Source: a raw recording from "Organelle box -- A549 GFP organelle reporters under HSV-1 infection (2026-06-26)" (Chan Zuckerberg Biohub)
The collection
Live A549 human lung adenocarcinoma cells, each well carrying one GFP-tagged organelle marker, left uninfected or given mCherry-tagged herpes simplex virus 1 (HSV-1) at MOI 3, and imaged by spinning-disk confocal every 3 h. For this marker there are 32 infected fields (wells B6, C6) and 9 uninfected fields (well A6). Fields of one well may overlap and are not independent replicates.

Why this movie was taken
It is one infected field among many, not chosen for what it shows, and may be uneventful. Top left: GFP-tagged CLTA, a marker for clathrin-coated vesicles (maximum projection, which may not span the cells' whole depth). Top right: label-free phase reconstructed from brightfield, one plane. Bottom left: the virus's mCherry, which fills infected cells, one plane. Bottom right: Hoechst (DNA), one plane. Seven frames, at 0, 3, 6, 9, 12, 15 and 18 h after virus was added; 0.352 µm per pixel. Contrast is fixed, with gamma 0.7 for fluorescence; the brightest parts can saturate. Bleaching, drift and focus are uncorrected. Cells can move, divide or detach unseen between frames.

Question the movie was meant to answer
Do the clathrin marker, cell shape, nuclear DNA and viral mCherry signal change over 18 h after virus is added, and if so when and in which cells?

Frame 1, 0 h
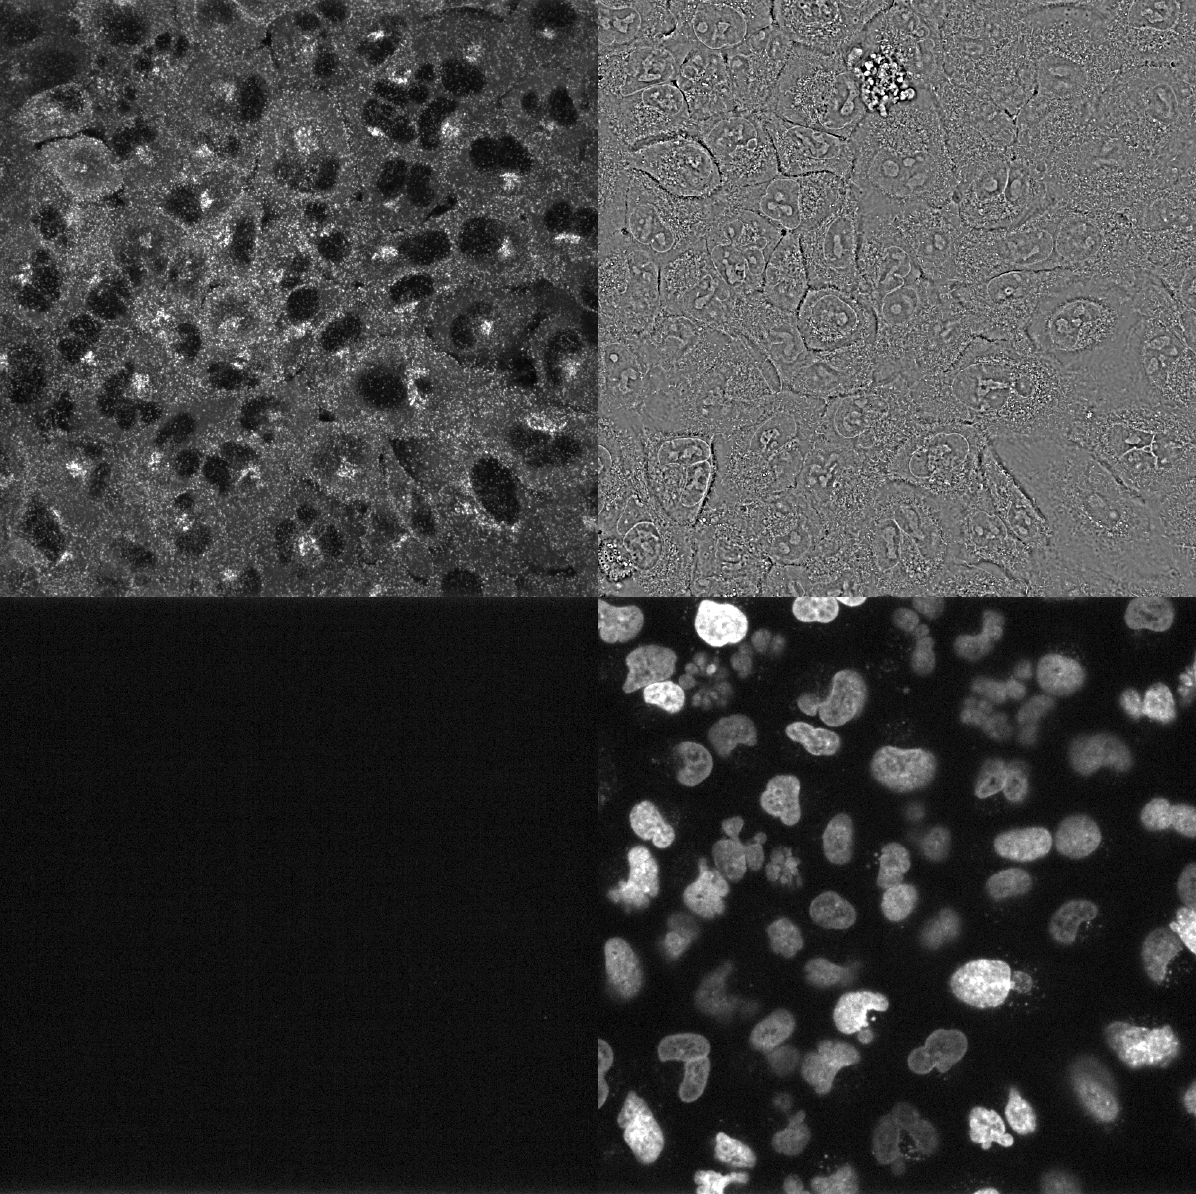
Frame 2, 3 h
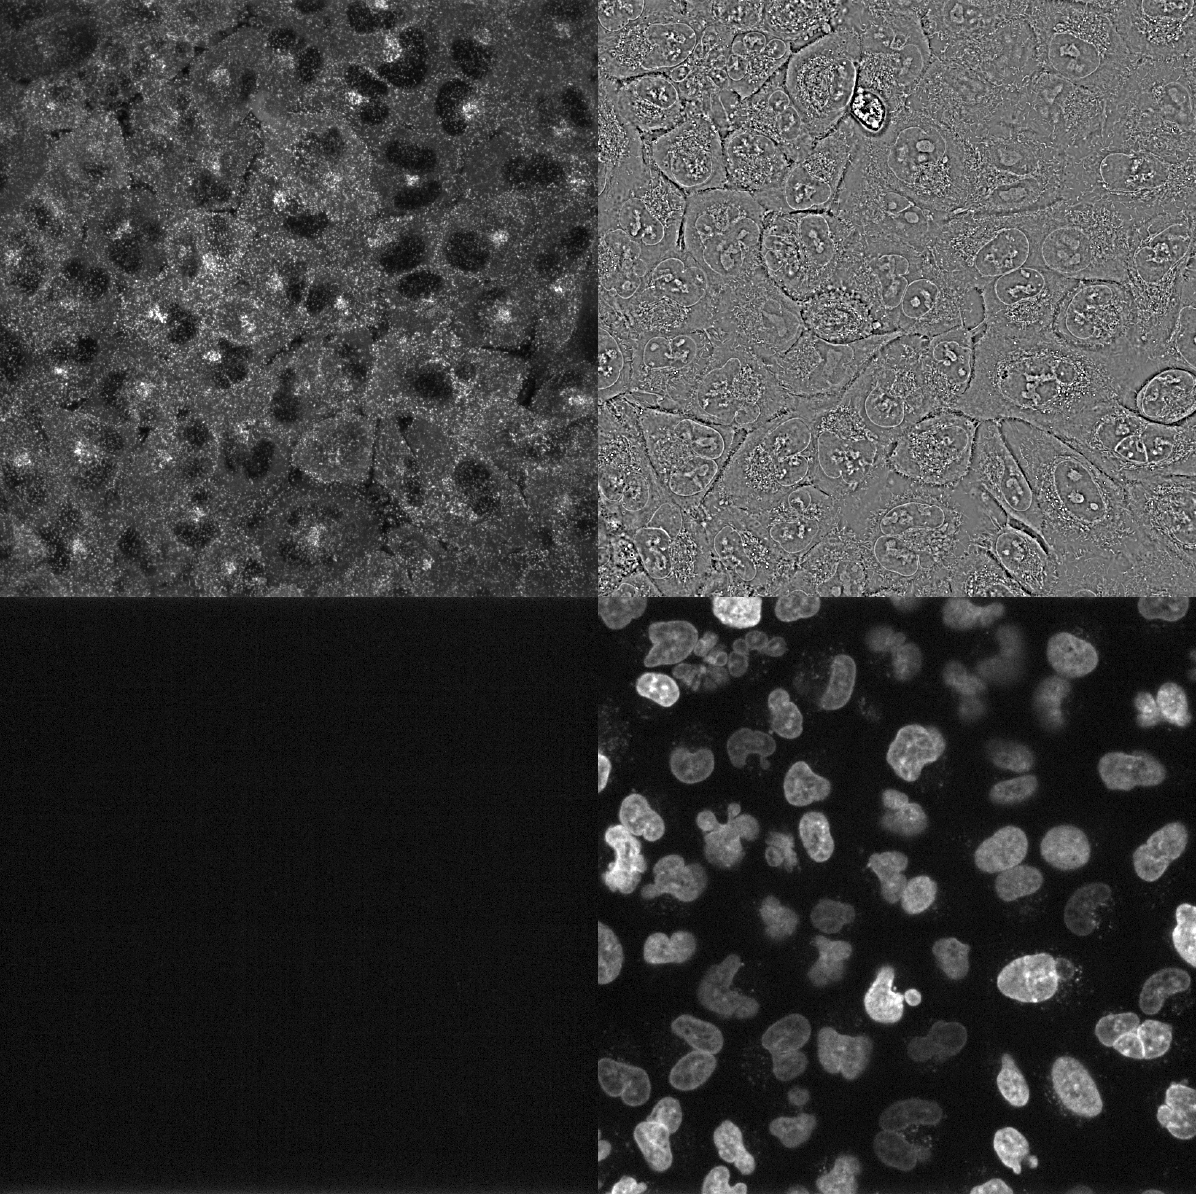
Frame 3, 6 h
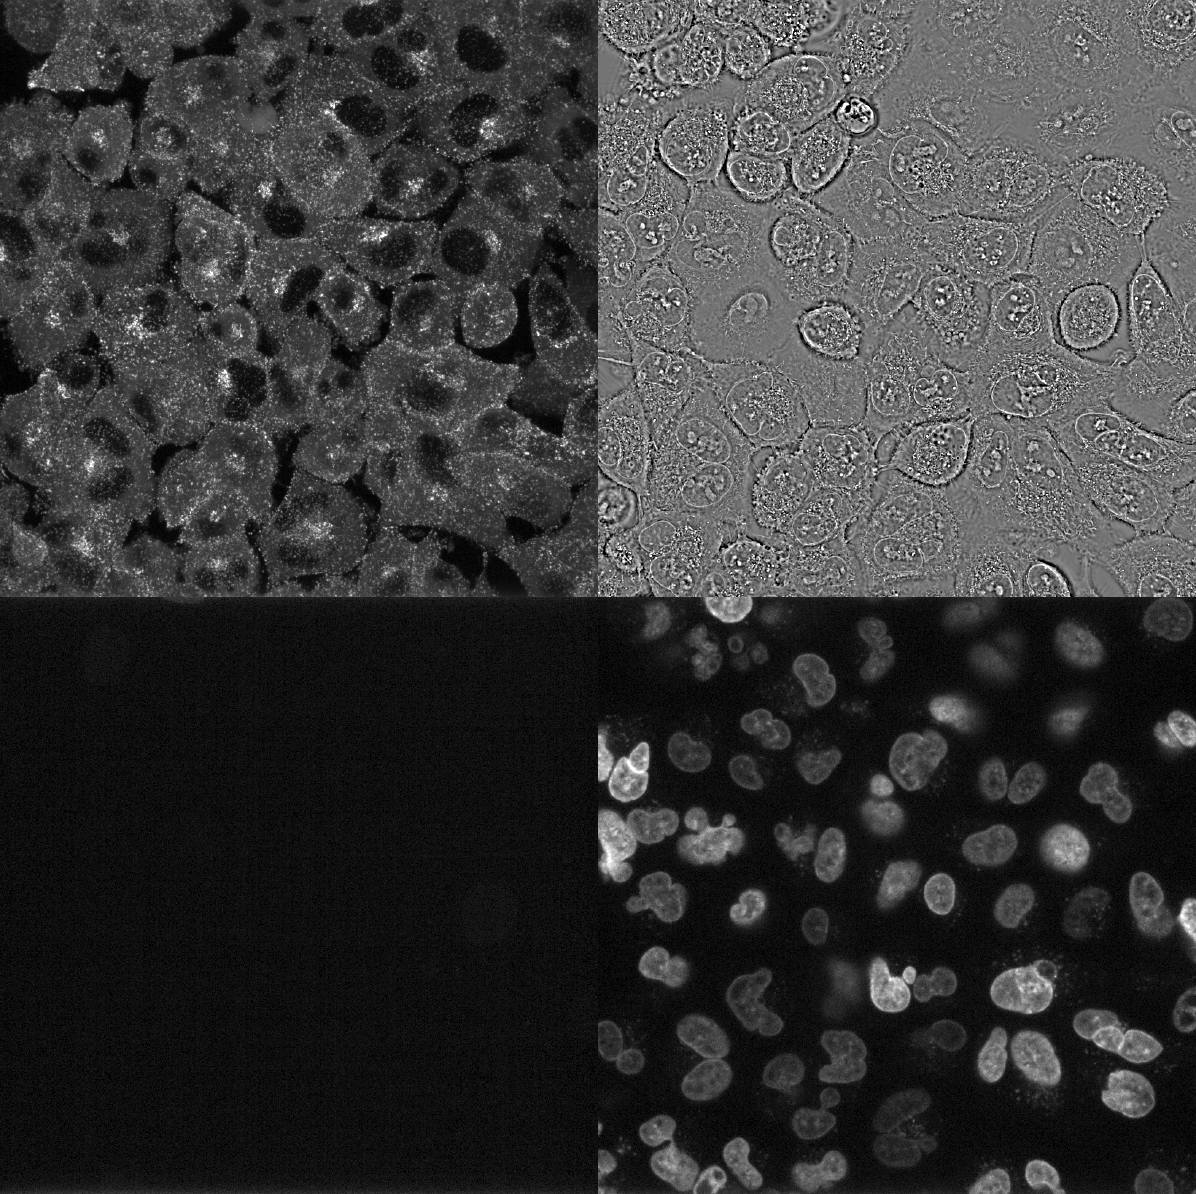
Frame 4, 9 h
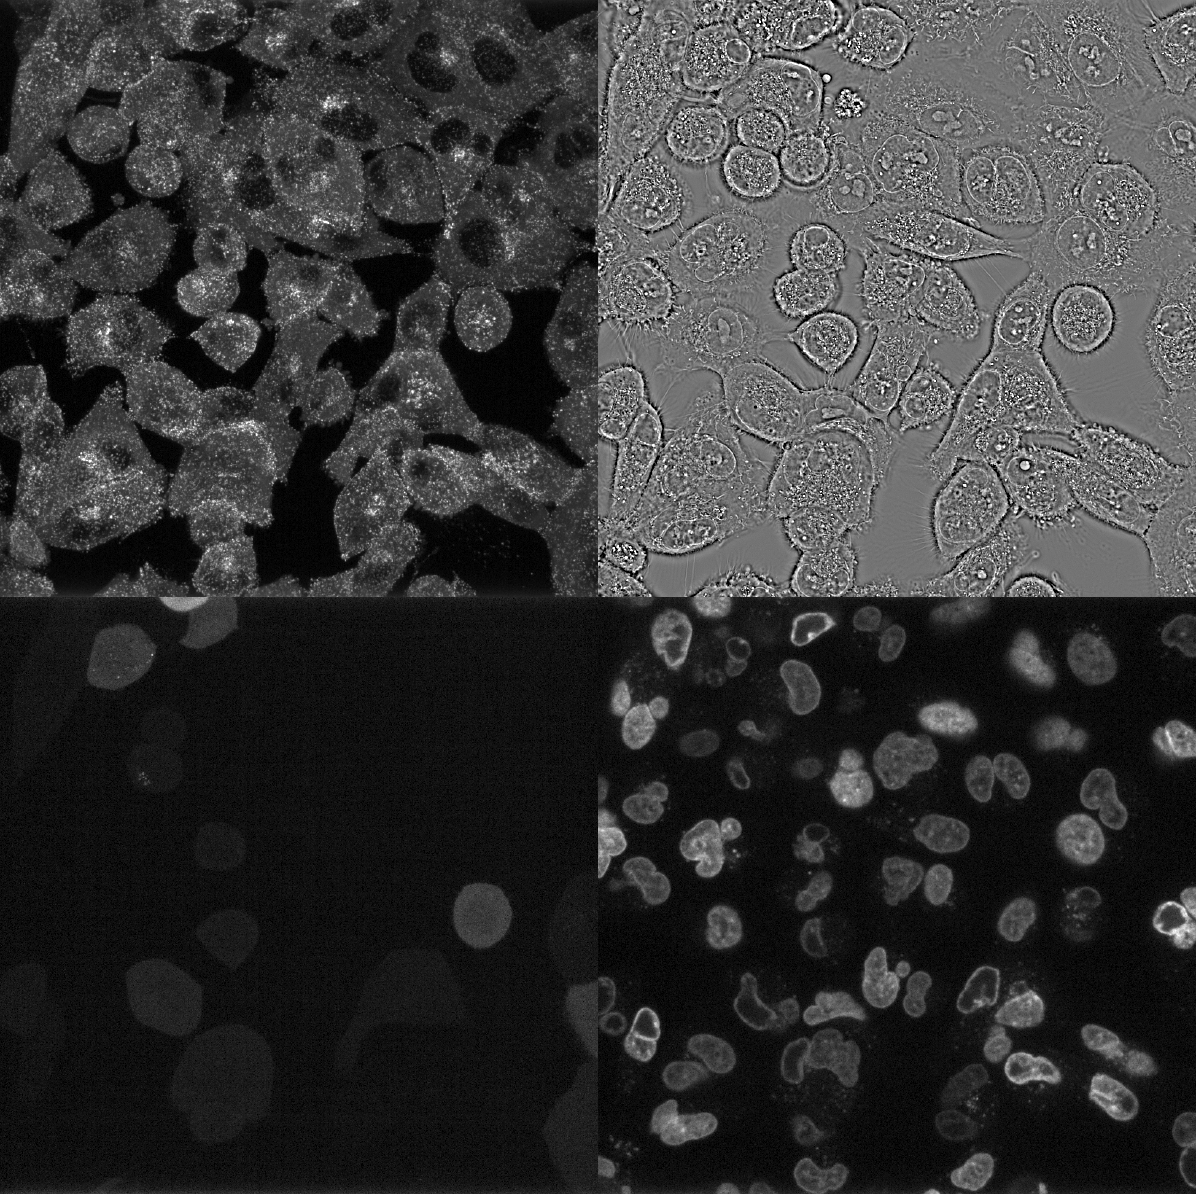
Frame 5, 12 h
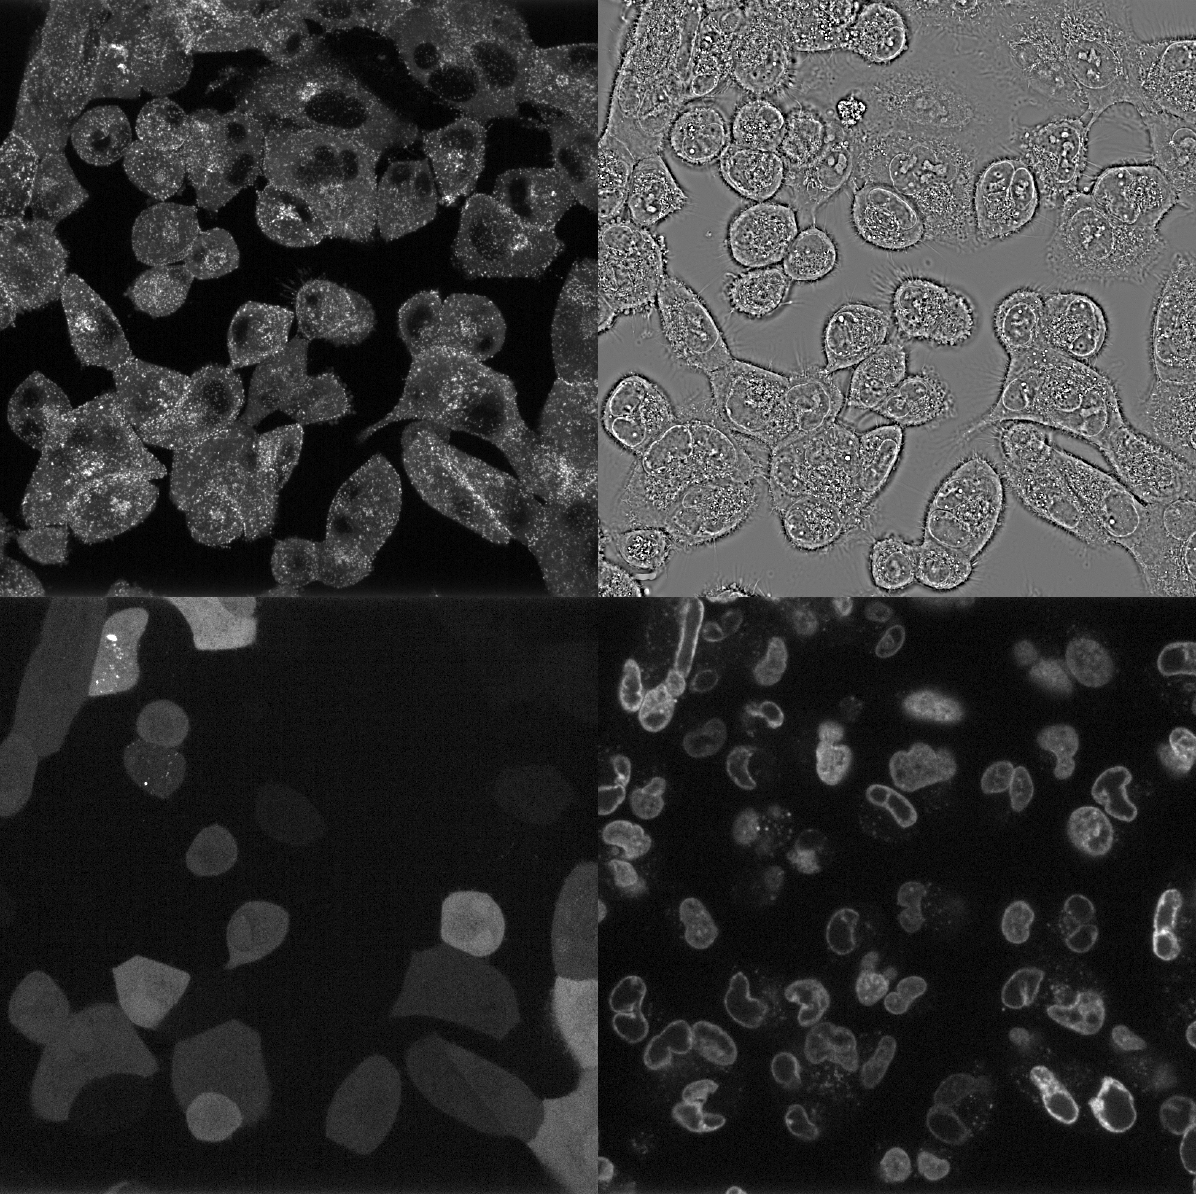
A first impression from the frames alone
Cells retract across the sheet before most express the viral reporter. Seen: at 6 h many cells have pulled in and gained thick phase edges while only about four carry mCherry; by 9 h the sheet breaks into islands and some rounded cells are still negative. The notes report that uninfected fields spread over the same period and that two other infected fields retract on the same schedule. Inference: contraction may be driven by incoming virion proteins, by early viral genes expressed before the reporter, by a signal from neighbours, or by something in the inoculum. Mechanical pulling by a few infected cells seems too local to explain it.

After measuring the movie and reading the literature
Herpes-infected cells pull in before their reporter glows
In herpes-infected lung cells, many cells thicken and pull in hours before the virus's red reporter can be seen in them, and nearly all that could be followed later turned red, so this is most likely ordinary early infection damage seen ahead of a slow reporter, although its cause was not tested.

What could not be tested comes first: the archive has no virus-free inoculum, no inactivated virus and no early viral stain, so the cause of the retraction stays open.

What is seen is the order. At 6 h, 85 of 189 nuclei without detectable mCherry in three infected fields lie in cells with raised phase roughness, against 5 of 114 in two uninfected fields at 6-9 h. In the main field the sheet goes from closed at 3 h to 3% open at 6 h and 17% at 9 h, while mCherry covers 0, 2 and 27% of cell area. Two more infected fields, from both wells, do the same; uninfected fields close their gaps instead, though they began sparser. Some roughening is present by 3 h (45 of 197 nuclei), earlier than the reader said.

'Across the sheet' is too strong. Open area at 6 h is 3-6%, and the sheet breaks at 9 h, when 27-57% of cell area is positive. Gaps favour the surroundings of cells positive by 9 h in two of three fields; the third shows no such link.

Were the retracted negatives infected? All 45 that could be followed from 6 h later turned positive, but 40 were lost, and flat negatives did nearly the same (51 of 54). Retraction scarcely predicted the next frame's reporter: 26 of 55 against 26 of 66 from 6 h, and 24 of 43 against 14 of 25 from 9 h. In C6_5 two measures even ran the other way. So the fates show that 'negative' mostly means 'not yet', but do not prove that each cell retracts because of its own infection. I still favour early cell-autonomous damage, at about 70%, because whole single cells round and HSV-1 is known to do this; neighbour effects, virion proteins and inoculum remain possible.

The single-plane mCherry can miss dim positives, which would make retraction look earlier relative to infection. The GFP projection could drop thin edges, but phase shows the same gaps.

The nearest paper opened saw HSV-1 cytopathic effect label-free from 8-10 h in HeLa; another uncouples reporter and rounding in the opposite direction. What is left as new is a modest count: retracted, reporter-negative A549 cells at 6 h, most later positive. It is useful as a warning that mCherry-negative at 6-9 h does not mean uninfected. An immediate-early protein stain at 6 h beside a virus-free inoculum would settle the cause.

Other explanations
1. Neighbour effect (release, pulling or local signal), about 12% as main cause. For: gaps lie near early positives in 2 of 3 fields; retraction does not predict own onset well. Against: whole single negative cells round with thick rims, and near-positive geometry alone favours gaps there.
2. Incoming virion proteins acting directly, about 8%. For: roughness is already raised in 45 of 197 nuclei at 3 h. Against: cover is unchanged 0-3 h (0.992 to 0.997, 0.958 to 0.956, 0.949 to 0.951).
3. Something in the inoculum or a diffusible signal, about 7%. For: nothing excludes it; flat and raised cells turn positive alike. Against: patches of the main field stay flat.
4. Crowding, focus or imaging, about 3%. For: infected fields start denser. Against: uninfected fields crowd and close (cover 0.62 to 0.92, 0.63 to 0.95 by 18 h) with median roughness 26-31 at 18 h against 46-47.

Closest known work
PMC6249643 (passages opened): nearest. Label-free live imaging of HSV-1-GFP (CMV promoter, MOI 10) in HeLa; cytopathic effect from 8-10 h on. Same: virus, label-free shape change, similar time. Differs: cell line, dose; passages read give no per-cell order of shape against reporter. What is left as new: counting retracted, reporter-negative A549 cells at 6 h and their later fate.
PMC10317221 (passages opened): cytopathic effect described as rounding and broken contacts; virus lacking VP22 expresses GFP in all cells at 20 h without rounding. Differs: fibroblasts, the opposite uncoupling.
PMC5215335 (passages opened): pUL7-pUL51 holds focal adhesions; mutant-infected cells round sooner, while wild type keeps focal adhesions at 8 h. Differs: fixed cells.
PMC10374626 (passages opened): fixed single-cell HSV-1 states; HeLa neighbours altered at 9-12 h; the p-ERK neighbour effect was not seen in A549. Differs: no retraction timing.
PMC5676043 (passages opened): live reporter onset varies between cells. Differs: passages read do not treat retraction.
PMC8500954 (passages opened): active RhoA and stress fibres rise at 12 h in trabecular cells. Differs: cell type.

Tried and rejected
A fixed one-level mCherry threshold without flat-fielding called about 42% of empty frames positive; replaced by background subtraction with a 2-level cut, zero in uninfected fields. Nearest-nucleus tracking lost 28-32 nuclei per field from 6 h, so fates are from survivors of tracking and links may be wrong. Tracked roughness against onset at 6 h gave mixed results: main rho -0.39 (P=0.03), C6_5 +0.09, B6_13 -0.19; local gap fraction gave C6_5 -0.44 (P=0.009), main 0.01. Many correlations were run without correction. Gap position against cells positive at 6 h showed no consistent concentration, which argues against pulling by the few earliest positives. Raw distance profiles are partly geometric, hence the shifted null. Nuclear rim index was dropped as proof of infection because it was higher in infected fields already at 0 h (0.68-0.69 against 0.62-0.64). A rounded cell dark at 12 and 15 h (0.59, 1.19) and bright at 18 h (14.7) was followed by position only.

